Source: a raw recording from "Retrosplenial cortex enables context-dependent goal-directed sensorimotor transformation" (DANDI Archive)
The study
Thirsty head-fixed mice lick for water within 1 s of a 3 ms single-whisker deflection, rewarded only under one of two background noises (alternating every 20 trials); licking after a 10 ms tone is always rewarded. The authors ask how context changes cortical activity from sensation to movement.

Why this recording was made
One of many sessions imaging left dorsal cortex with calcium indicators or calcium-insensitive controls; not chosen for its content. Awake mouse RD049, widefield through cleared skull, no single cells. Marker: GCaMP6f in layer 2/3 excitatory neurons (inferred; file says GFP); brighter means more population calcium, but blood volume also alters brightness. One dF/F panel, each pixel's 25th percentile subtracted, black -2.3% to white +4.2%; no haemodynamic, motion or bleaching correction applied here. Anterior right, lateral up, midline at bottom; top right is outside the brain and can flicker. Approximate atlas positions (x, y %): whisker S1 (36,42), whisker S2 (34,26), tongue/jaw S1 (61,41), tongue/jaw M1 (74,52), whisker M1/M2 (70,81), retrosplenial (43,90). 0-29.85 s, 0.15 s per frame (15 raw frames averaged), so fast sequences blur. Brown noise (whisker unrewarded): whisker deflections 2.9 and 19.6 s, no-stimulus trial 11.8 s, no lick response to any; other movements unlisted.

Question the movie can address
Does cortical brightness change around whisker deflections, or at other times, in the unrewarded context, and where?

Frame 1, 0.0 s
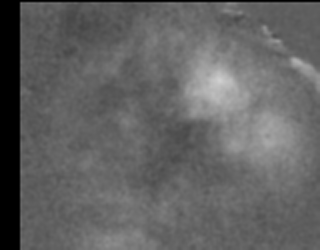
The dorsal cortex of this awake mouse is a set of linked sensory and motor maps, seen here through GCaMP6f in layer 2/3 excitatory neurons, whose pooled calcium rises when many of them fire. In mice generally, a whisker deflection reaches whisker S1 and S2 via brainstem and thalamus, then whisker motor cortex through corticocortical connections; licking engages tongue/jaw sensory and motor areas. Under brown noise the whisker stimulus earns no water, so the experiment asks whether the sensory response survives and where along this route to action it is altered.

Before any listed stimulus, the cortex is already active in an orofacial pattern. The strongest signal lies around, and slightly anterolateral to, tongue/jaw S1, with a weaker patch around and anterior to tongue/jaw M1. Joint sensory and motor engagement would fit jaw, tongue or other facial movement, with feedback from the mouth, but movement is not shown, and blood volume could contribute. Whisker S1 and S2 stay near baseline, so no whisker response is evident, and the cortex between them and tongue/jaw M1 is relatively low. Posterior medial cortex near retrosplenial is faintly raised. The first deflection at 2.9 s will therefore arrive in a cortex with its own ongoing activity, rather than a silent one.

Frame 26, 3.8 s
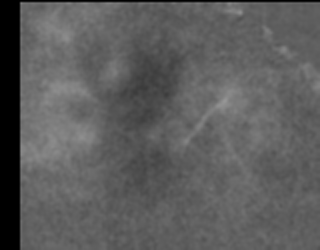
Ongoing activity moves between orofacial and somatosensory cortex before any stimulus arrives. The tongue/jaw signal collapses within 0.6 s and dips below baseline, deepest just anterior to tongue/jaw S1 and, by 1.2 s, anterior to tongue/jaw M1. Reduced firing could cause this, as could light absorption by blood drawn in after activity. Patches medial to whisker S1 and then between the whisker areas and tongue/jaw S1 engage meanwhile. Orofacial cortex re-engages weakly at 1.5 s and, at 2.0-2.3 s, about as strongly as at the start, peaking lateral to tongue/jaw S1 with a partner at tongue/jaw M1, so mouth or face movement probably recurs.

The 2.9 s deflection evokes no separable response. A focus medial to whisker S1 reaches about +1.9% by 3.2 s, but activity of similar strength already occupied this region at 2.7 s. Whisker S1 only regains its 2.7 s level and whisker S2 falls. In another recording from this mouse, two of three deflections raised both together by about 1.5% within 0.15 s; a weaker response here could be hidden by ongoing activity. Whisker motor cortex shows no clear rise and tongue/jaw M1 little, consistent with no lick. By 3.8 s cortex around and anterior to whisker S1 is low and posterior cortex, probably visual, is raised.

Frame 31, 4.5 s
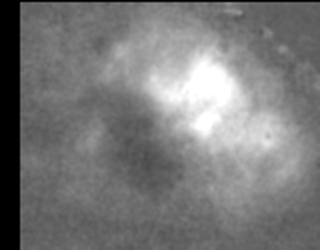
Orofacial cortex now re-engages strongly, more than a second after the deflection, so this is better explained by mouth or face movement than by a direct whisker response. At 3.9 s two weak foci appear on either side of tongue/jaw S1. By 4.1 s the anterior one is intense and cortex around and anterior to tongue/jaw M1 has joined. The anterior focus then dims while the motor patch persists, and by 4.5 s a second, larger surge spans tongue/jaw S1 and its lateral surroundings, exceeding +4.2%. Two pulses could mean repeated jaw or tongue movements with sensory feedback; a late lick outside the 1 s window is possible, but none is shown. So fast a rise favours calcium over blood volume.

Posterior activity fades meanwhile. Cortex around whisker S2 is modestly raised, whisker motor cortex only faintly, and cortex anteromedial to whisker S1, probably limb somatosensory, stays low. The 0.15 s bins cannot establish whether sensory or motor cortex leads.

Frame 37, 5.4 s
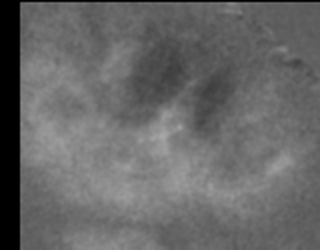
The orofacial episode ends, and cortex divides into a quiet face area and mildly active surroundings. The surge fades over about a second. At 4.7 s activity extends toward whisker S2, with a brief focus just lateral to it, and by 4.8 s its peak lies posterolateral to tongue/jaw S1. This could reflect feedback from other parts of the face, perhaps including whiskers. Whisker S1 roughly follows the cortex-wide level, reaching no more than about +1.3%, which argues against a delayed deflection response.

At 5.1 s posterior cortex, probably visual, and cortex around and anterior to tongue/jaw M1 brighten together while face sensory activity wanes, suggesting a change in movement or arousal. By 5.3 s sensory activity is a narrow strip running posteromedially between whisker and tongue/jaw S1, perhaps toward forelimb S1; only its medial end persists at 5.4 s.

Cortex on both sides of the strip then falls to or below baseline, as after the first orofacial episode. Delayed blood inflow, reduced firing or both could explain this. Whisker motor cortex shows only a modest, diffuse rise.

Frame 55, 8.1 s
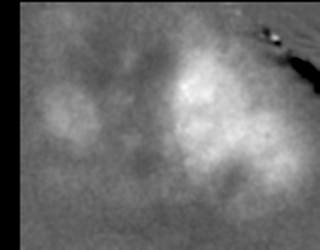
With no stimulus due, cortex cycles through different body maps, then dips and rebounds into a broad orofacial activation. At 5.8 s a strip medial to whisker S1, probably limb somatosensory cortex, is active along with frontal cortex between tongue/jaw M1 and whisker motor cortex and a weaker posterior band, perhaps reflecting limb or postural movement; the brain's anterolateral edge also changes and stays changed to 8.1 s, as if posture were held. By 6.8 s activity has moved between the whisker areas and tongue/jaw S1, possibly other facial representations. That patch is below baseline by 7.1 s, while a band medial to tongue/jaw S1 runs toward frontal cortex. A reversal this quick probably reflects falling calcium.

At 7.8 s a deep dip spans the whisker areas and probable limb cortex while tongue/jaw S1 and M1 are already rising. One 0.15 s bin later whisker S1 has recovered from -1.3% to +1.0%, so a brief fall in firing is likelier than blood alone. By 8.1 s tongue/jaw S1 and M1 are strongly active, brightest posterolateral to tongue/jaw S1, about as widely as at 4.5 s. Jaw or tongue movement with sensory feedback is the likeliest cause. A posterior patch, probably visual, rises too, whereas whisker S1 and whisker motor cortex stay well below the surge. Such surges clearly need no whisker deflection.

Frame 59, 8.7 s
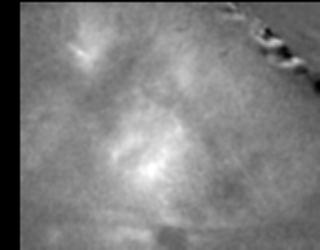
The cortex hands over from an orofacial to a probable body-movement pattern, again without a stimulus. The tongue/jaw S1 and M1 surge is still strong at 8.2 s, falls to about half to two-thirds of its peak by 8.4 s and is a third to a half of it at 8.7 s; the posterior, probably visual, patch fades too. As the surge wanes, a small focus appears medial to whisker S1 at 8.4 s, and by 8.7 s a broad, intense patch reaches anteromedially from it, probably across limb and trunk somatosensory cortex.

At 8.6 s vessels and the midline stand out sharply, so the brain probably shifted during a vigorous movement. A mouse expressing calcium-insensitive GFP shows similar midline and vessel outlines, but no limb-area patch this compact. The focus also preceded the shift and the patch strengthens as the outlines fade, favouring real activity from limb or trunk feedback, although amplitudes at 8.6 s are unreliable.

A strip posterolateral to whisker S2, perhaps auditory cortex, also builds from 8.2 s, possibly hearing self-made sound, though its later V shape suggests a vessel contribution. Whisker S1 is raised only at the patch's edge, and whisker motor cortex shows no focus.

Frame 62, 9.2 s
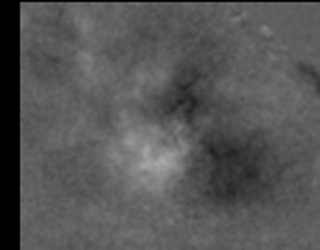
The body-movement episode winds down, while cortex around tongue/jaw areas drops below baseline. Probable limb and trunk somatosensory cortex dims steadily from 8.7 s but remains the most active region at 9.2 s, so sensory feedback is probably waning. Its outlasting the midline and vessel outlines strengthens the case for real activity. The possible auditory strip has lost its V shape and mostly faded by 9.0 s.

A low focus appears by 9.0 s just posterolateral to tongue/jaw S1, where the 8.1 s surge peaked, and deepens at 9.2 s with fine, branching dark lines. That timing, place and vessel-like form favour blood inflow after activity, though reduced firing could add to it. A second low region spreads laterally from near whisker motor cortex toward tongue/jaw M1. It grows around a small dark spot that had been there since about 7.2 s, before the orofacial surge, so that surge's blood inflow cannot explain its start; reduced frontal firing or a slower local vascular change is plausible. Whisker S1 and S2 show no distinct response.

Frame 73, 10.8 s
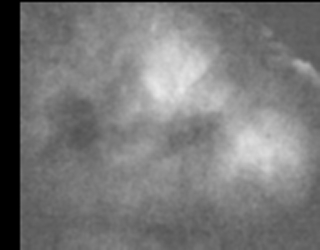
A deep dip follows the body-movement episode, then gives way to another orofacial surge. By 9.4 s the limb and trunk patch is gone, and the two low regions have joined. The trough is deepest at 9.6 s and lasts to about 10.1 s, below -2.3% medial to tongue/jaw S1, in probable forelimb cortex. Its branching, vessel-like outline and 0.9 s lag behind the 8.7 s peak favour blood inflow absorbing light. Calcium-insensitive GFP shows similar branching dips, so no fall in firing is needed to produce one, although reduced frontal firing is not excluded.

By 10.2 s a compact focus posterolateral to tongue/jaw S1 brightens, with a weaker one medial to tongue/jaw M1. The face focus dims briefly, grows again at 10.5 s and is broad and intense with the motor focus by 10.8 s, while the dip lingers faintly between them. Probably a jaw, tongue or other facial movement drives motor output and sensory feedback; the dip may mask the motor onset, so sensory cortex cannot be said to lead. Whisker S1 is only mildly raised and whisker motor cortex shows no focus. This surge precedes the 11.8 s no-stimulus trial, so no deflection evoked it.

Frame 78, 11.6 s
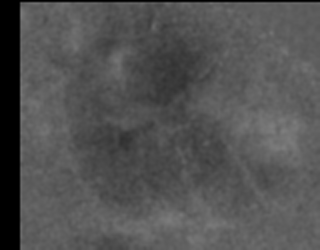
The orofacial episode gives way to a brief, wider sensory activation, then cortex sinks to or below baseline just before the 11.8 s no-stimulus trial. By 10.9 s tongue/jaw S1 has dropped by about a quarter and tongue/jaw M1 by nearly half, while a compact focus around whisker S1 and a broader patch medial to it, probably limb somatosensory cortex, have brightened. The brain edge shifts in that bin, so whisking or body movement could add this feedback. Activity is diffuse by 11.1 s, but the whisker S1 focus lingers until 11.4 s with no deflection, so self-generated activity is enough to produce one.

From 11.4 s a dip opens where the facial surge peaked, and by 11.6 s it deepens and spreads through limb and medial cortex. Its place and 0.6-0.8 s lag fit blood inflow. However, the cortex as a whole falls by about 0.6% in that last 0.15 s bin, so falling firing probably contributes. Cortex anterior to tongue/jaw M1 surged too, yet stays mildly raised, probably because residual activity offsets any blood effect. Whisker motor cortex shows no distinct activation.

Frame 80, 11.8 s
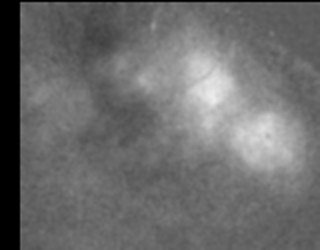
Orofacial cortex re-engages abruptly, with tongue/jaw S1 and the cortex anterior to tongue/jaw M1 both strongly active at 11.7 s and brighter still by 11.8 s. The sensory peak sits at and slightly anterolateral to tongue/jaw S1, more anterior than the 8.1 s and 10.8 s surges, so a different mix of mouth or face inputs is probably engaged. Both areas rise in the same 0.15 s bin, so neither can be said to lead. Jaw or tongue movement with sensory feedback is likely. It need not be a lick: none was scored as a response, and nothing was delivered on this trial.

By 11.8 s a weaker small focus joins just anterior to the whisker areas, with a diffuse posterior, probably visual, rise, while whisker S1 and its medial border stay low and whisker motor cortex is near baseline. The medial dip fills in within 0.3 s as the whole cortex brightens, so returning activity may be covering any blood that remains there; speed alone does not show that the blood has cleared.

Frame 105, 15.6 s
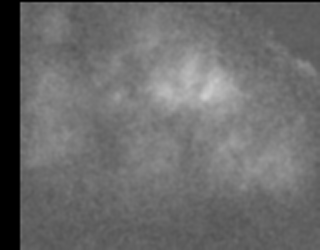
With nothing delivered on the 11.8 s trial, the cortex moves through several body maps and briefly joins them. Whisker and limb cortex dip at 12.0-12.2 s. By 12.4 s tongue/jaw S1 has collapsed while cortex anterior to tongue/jaw M1 stays active. Whisker S2, a focus medial to whisker S1 and cortex near retrosplenial brighten, so whisker S2 activation needs no deflection. At 13.1 s activity returns lateral to tongue/jaw S1, and tongue/jaw M1 pulses about every 0.3 s until 13.8 s, perhaps during repeated mouth movements that these bins cannot fully resolve.

At 13.8 s facial, probable limb somatosensory and frontal cortex are active together, about half of cortex exceeding +1%, with whisker motor cortex moderate and whisker S1 weak. Combined face and body movement is likely; arousal could contribute. By 14.4 s this has collapsed.

Tongue/jaw S1's anterior border and cortex anterior to tongue/jaw M1 then dip sharply at 14.7 s and recover within 0.15-0.3 s; tongue/jaw activity drops again for one bin at 15.5 s. Such quick reversals favour reduced firing over blood inflow. Between them tongue/jaw S1's lateral border surges at 15.0-15.3 s while cortex farther anterior rises little, suggesting that facial sensory and frontal engagement vary separately. By 15.6 s both are moderately active again.

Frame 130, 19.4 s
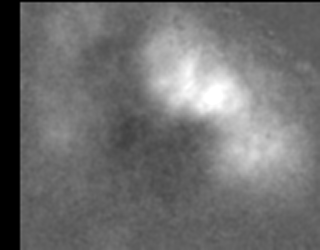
Orofacial cortex switches off, then surges twice, the second time just before the 19.6 s deflection. By 16.2 s tongue/jaw S1 and M1 are low, while whisker S1's medial border and probable limb cortex are mildly active, perhaps from body movement. The tongue/jaw S1 dip lasts until about 17.4 s, long enough for blood inflow to contribute. Posterior, probably visual, cortex is deeply low by 17.4 s after only weak activity, so reduced firing or a wider vascular change fits better than inflow after a local surge.

The first surge is among the strongest so far. At 17.7 s cortex lateral to tongue/jaw S1 jumps by more than 3% in 0.15 s, with frontal cortex in the same bin. By 17.9 s it exceeds +4.2%, and whisker S1, whisker S2 and whisker motor cortex join, the last at about +2.3%, its strongest activation so far. Facial movement with whisking could produce this, without a deflection. Frontal activity fades first; the patch lateral to tongue/jaw S1 lasts until about 18.5 s.

At 19.1 s a focus anterior to whisker S2 and one medial to tongue/jaw M1 reappear. By 19.4 s tongue/jaw S1, its lateral surroundings and frontal cortex are intensely active, probably reflecting mouth or face movement. Whisker S1 and adjoining limb cortex are low, and orofacial activity already under way cannot be credited to the deflection.

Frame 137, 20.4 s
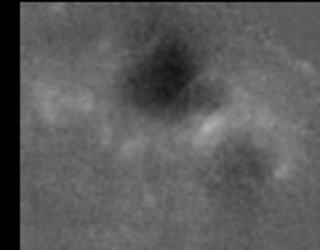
Whisker cortex now gives a strong candidate stimulus response. Just before the 19.6 s deflection, orofacial activity is falling steeply and whisker S1 is at baseline. In the first full bin after it, compact foci appear at whisker S1 and just posterior to whisker S2, both areas rising by about 2% while cortex as a whole gains about 0.6%. They strengthen and spread medially by 19.8 s, whisker S1 reaching about +3%. In other mice a whisker deflection likewise evokes paired S1 and S2 foci [PMC8285666], and two of three deflections in another recording from this mouse raised both in the first bin. Sensory input surviving in the unrewarded context is therefore likely. Still, face sensory cortex and cortex anterior to tongue/jaw M1 rise in the same bin, so movement or arousal could contribute. Whisker motor cortex shows only a diffuse rise to about +1%.

By 20.1 s the whisker response has fallen by about two-thirds, leaving weak activity through probable limb cortex. Tongue/jaw M1 stays at about +1 to +1.5% until 20.3 s, without the large joint orofacial surge seen earlier and with no lick recorded. A dip posterolateral to tongue/jaw S1 deepens steadily to 20.4 s, about a second after the 19.4 s surge, favouring blood inflow. A shallower dip medial to tongue/jaw M1 could also reflect reduced firing.

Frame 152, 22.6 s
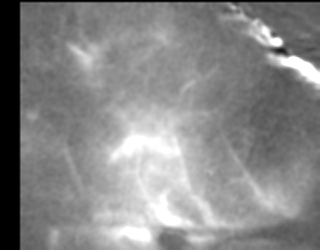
Cortex moves from orofacial to whisker activity, then to a probable vigorous body movement, with no stimulus due. At 20.7 s a band spanning tongue/jaw S1's anterior border and tongue/jaw M1 brightens with a limb focus medial to whisker S1, and after a partial fall it brightens again at 21.0 s, suggesting repeated face movement combined with limb movement. Most motor activity fades by 21.2 s, leaving a focus just medial to tongue/jaw S1, possibly forelimb. The dip posterolateral to it shrinks over about a second, fitting slow blood clearance.

At 21.9 s a small focus appears at whisker S1, 2.3 s after the deflection, with a fainter one near S2. By 22.1 s the S1 focus reaches about +2.2%, close to its first-bin level after 19.6 s and at the same site, while S2 stays below +1%; activity then spreads to probable forelimb S1. Self-generated whisking is a likely cause, so a whisker S1 focus alone cannot prove that a response was evoked. The joint S1 and S2 rise seen after 19.6 s is not reproduced here.

By 22.6 s probable limb and trunk cortex is intensely bright, but sharp vessel, midline and brain-edge outlines show strong brain displacement. As at 8.6 s, real sensory feedback is plausible; its size, and the low tongue/jaw M1 signal, cannot be trusted.

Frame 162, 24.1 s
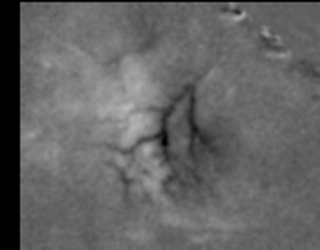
The probable body-movement episode runs its course across somatosensory cortex, then blood inflow follows it. By 22.8-22.9 s an intense focus sits medial to tongue/jaw S1, probably forelimb cortex. It sharpens while the midline artefact stays constant and persists at 23.1-23.2 s as that artefact fades, favouring real limb feedback. By 23.4 s it has dimmed and the peak lies more posteromedially, probably in hindlimb or trunk cortex. A broad band from whisker S2 through whisker S1 to this focus strengthens to 23.9 s, whisker S1 reaching about +3.3%, slightly above its level after the 19.6 s deflection. Whisking within a wider body movement is likely, since this comes more than 4 s after the deflection. Tongue/jaw M1 only recovers toward baseline.

Between 23.9 and 24.1 s most of this signal collapses. Firing probably falls abruptly, but the midline and brain edge change too, so the brain's return toward its earlier position may contribute. Branching vessels around the forelimb site darken progressively from 23.4 s, about 0.5-1.2 s after its peak, the clearest sign yet of local blood inflow absorbing light.

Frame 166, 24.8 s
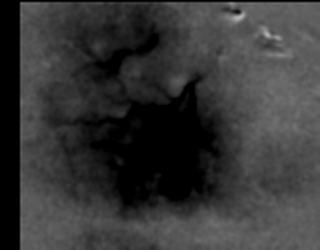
Blood is now flooding the somatosensory cortex that the body movement just engaged. Arteries probably dilate to supply oxygen and glucose to recently active tissue, and haemoglobin absorbs GCaMP6f excitation and emission light. Vessel branches darken and seem to widen first, then the tissue between them. The probable forelimb site, brightest at 22.9 s, is largely dark by 24.4 s. Probable hindlimb and trunk cortex, active at 23.4-23.9 s, follows by 24.8 s. This matching order, with a lag of about 1-1.5 s, strongly supports functional hyperaemia.

Residual activity persists between vessels until 24.6 s, then mostly vanishes in one bin, so falling firing probably adds to the dip. A second vessel-centred dip grows lateral to whisker S2, near possible auditory cortex, while frontal and midline cortex stay near baseline, arguing against global dimming. A weak focus posterolateral to tongue/jaw S1 may be renewed facial activity. Medial to whisker S1 the signal is below -2.3%, so calcium there cannot be read.

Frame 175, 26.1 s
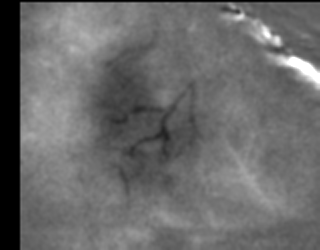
Somatosensory cortex recovers from the inflow as facial and frontal areas become active, so blood and calcium signals now separate more clearly. The dip is widest at about 25.1 s, reaching over whisker S1 and S2, then shrinks abruptly in the next 0.15 s as the cortex-wide signal rises by about 0.7%, so returning firing probably adds to clearance. By 26.1 s the tissue is approaching baseline while branching vessels remain dark, consistent with tissue blood clearing before the larger vessels.

Between the whisker areas and tongue/jaw S1, the weak focus seen at 24.8 s becomes a broad patch at 25.2 s, peaks near +2.9% at 25.4 s and mostly vanishes by 25.7 s. That speed and compactness favour calcium, probably from facial sensory feedback. Frontal cortex between tongue/jaw M1 and whisker motor cortex rises alongside it but outlasts it, shifting toward tongue/jaw M1 by 25.8 s.

Posterior cortex, probably visual and temporal, brightens from 25.6-25.8 s, possibly with arousal or movement, leaving cortex around whisker S1 and S2 relatively low. At 26.1 s a flaring brain edge suggests displacement, making the newest changes less certain.

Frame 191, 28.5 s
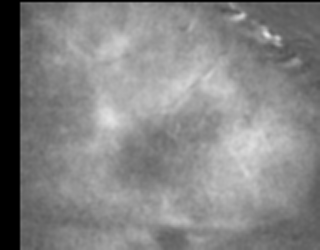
The cortex runs another probable body-movement episode, again followed by blood inflow, then becomes broadly bright. From 26.3 to 26.6 s the bright midline and sharp vessels show that the brain shifted. Probable limb cortex brightens between still-dark vessel branches, and by 27.3 s it forms several foci, the strongest medial to tongue/jaw S1, probably forelimb. These persist as the midline artefact fades, favouring real limb feedback.

By 27.8 s that activity has collapsed and the branching vessels running through it are dark. At 28.1 s the dip is compact and tissue-wide, about a second after the activity, matching the hyperaemia seen after 24 s, although reduced firing probably contributes.

By 28.5 s about three-quarters of cortex exceeds +1%, having risen gradually since 27.9 s. Calcium-insensitive GFP reaches comparably wide brightening in a different mouse, so this pedestal may partly be falling blood volume or movement. The compact foci on it are better evidence of firing: one at whisker S1's posteromedial border reaches about +3.3%, with a lateral patch near whisker S2, cortex lateral to tongue/jaw S1, and tongue/jaw M1 and its surroundings. Whisking with facial movement, or arousal, could explain them. Almost 9 s after the deflection, they are not plausibly a direct response.

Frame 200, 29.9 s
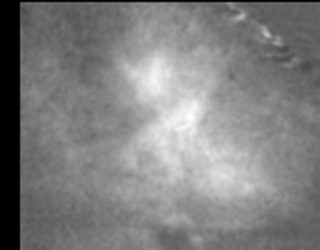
The cortex ends the movie still cycling through body maps with no stimulus due. At 28.8 s more than four-fifths of cortex exceeds +1%, the widest brightening of the movie, spanning the whisker areas, face cortex and frontal cortex; lower blood volume may add to it. By 28.9 s it concentrates posterolateral to tongue/jaw S1 and medial to tongue/jaw M1, then the face focus dims within 0.15 s, so falling calcium fits better than blood for that focus. At 29.4 s cortex lateral to tongue/jaw S1, tongue/jaw M1 and probable forelimb cortex are active together, perhaps during mouth and limb movement.

By 29.9 s activity has rebuilt, after a brief cortex-wide drop at 29.6 s, between the whisker areas and tongue/jaw S1, through probable forelimb cortex, to frontal cortex lateral to whisker motor cortex. The limb dip has refilled, as expected if blood clears and firing resumes. Whisker S1 is only moderately raised.

Overall, whisker S1 and S2 rose together sharply after 19.6 s, but no separable rise followed the 2.9 s deflection. Whisker S1 reached similar or higher levels without deflections, so two trials cannot isolate an evoked response or show a context effect without rewarded-context trials.

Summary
Layer 2/3 excitatory neurons in dorsal cortex form linked sensory and motor maps whose pooled calcium follows ongoing behaviour as well as external stimuli. Here the cortex never settled.

- Orofacial: Tongue/jaw S1 or its surroundings and cortex around or anterior to tongue/jaw M1 surged together at 0, 2.1, 4.1-4.5, 8.1, 10.8, 11.8, 17.7-17.9 and 19.4 s, usually for about a second or less. Mouth or face movement is the likely cause.
- Body: Probable limb and trunk somatosensory cortex was strongly active around 8.7, 22.6-23.9 and 26.3-27.3 s. Brain displacement accompanied each episode, so vigorous movement is likely, though early amplitudes are unreliable.
- Blood: Body episodes were followed by dips with dark vessel branches (9.6, 24.1-25.1 and 27.8-28.1 s), fitting activity-driven blood inflow, probably combined with falling firing. Calcium-insensitive GFP shows similar dips.
- Whisker: Whisker S1 and S2 rose together sharply after the 19.6 s deflection; no separable rise followed that at 2.9 s.

From 28.2 s most of the cortex brightened, perhaps partly through lower blood volume, and at 29.9 s face, probable forelimb and frontal cortex were active without a stimulus.

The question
Partly. After 19.6 s, compact foci appeared at whisker S1 and posterior to whisker S2 in the first full bin, both rising about 2% against 0.6% for the whole cortex. They strengthened by 19.8 s and had fallen by about two-thirds by 20.1 s. Around 2.9 s, a focus medial to whisker S1 brightened, but similar activity was already there at 2.7 s. Whisker motor cortex rose only diffusely or not clearly after either; its largest rise before any displacement came at 17.9 s, without a deflection.

Larger changes occurred without deflections, in orofacial cortex (8.1, 17.9 s) and probable limb cortex (8.7, 22.9 s). Whisker S1 foci also arose at 10.9, 22.1, 23.9 and 28.5 s. Two trials, without rewarded-context trials or movement records, therefore cannot isolate an evoked response or show a context effect.

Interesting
1. Hyperaemia followed the body map. The probable forelimb site, brightest at 22.8-22.9 s, darkened by 24.4 s; probable hindlimb and trunk cortex, active at 23.4-23.9 s, followed by 24.8 s. Local neurovascular coupling is likely (fairly confident), although falling firing and displacement contribute. Branching dips in GFP support the blood component; interleaved haemoglobin-sensitive illumination would test the calcium component.

2. Face sensory and frontal activity sometimes separated. They rose within the same bin at 11.7 and 17.7 s, but frontal cortex outlasted tongue/jaw S1 at 12.4 s and the most anterior motor cortex rose little during the 15.2 s face surge. Different jaw, tongue or facial movements may recruit them differently (moderate to low confidence). Unaveraged frames with face video or jaw-muscle recordings would test this; silencing motor cortex would test whether it drives the movement.

3. Pre-stimulus state may shape whisker responses. The clear response at 19.6 s began from baseline whisker S1 and S2; at 2.9 s both were already raised. In another recording from this mouse, the one deflection of three without a clear joint rise also met raised whisker S1, but one that worked did too, less strongly. This is speculative. Many deflections, sorted by prior activity and movement, would test it.

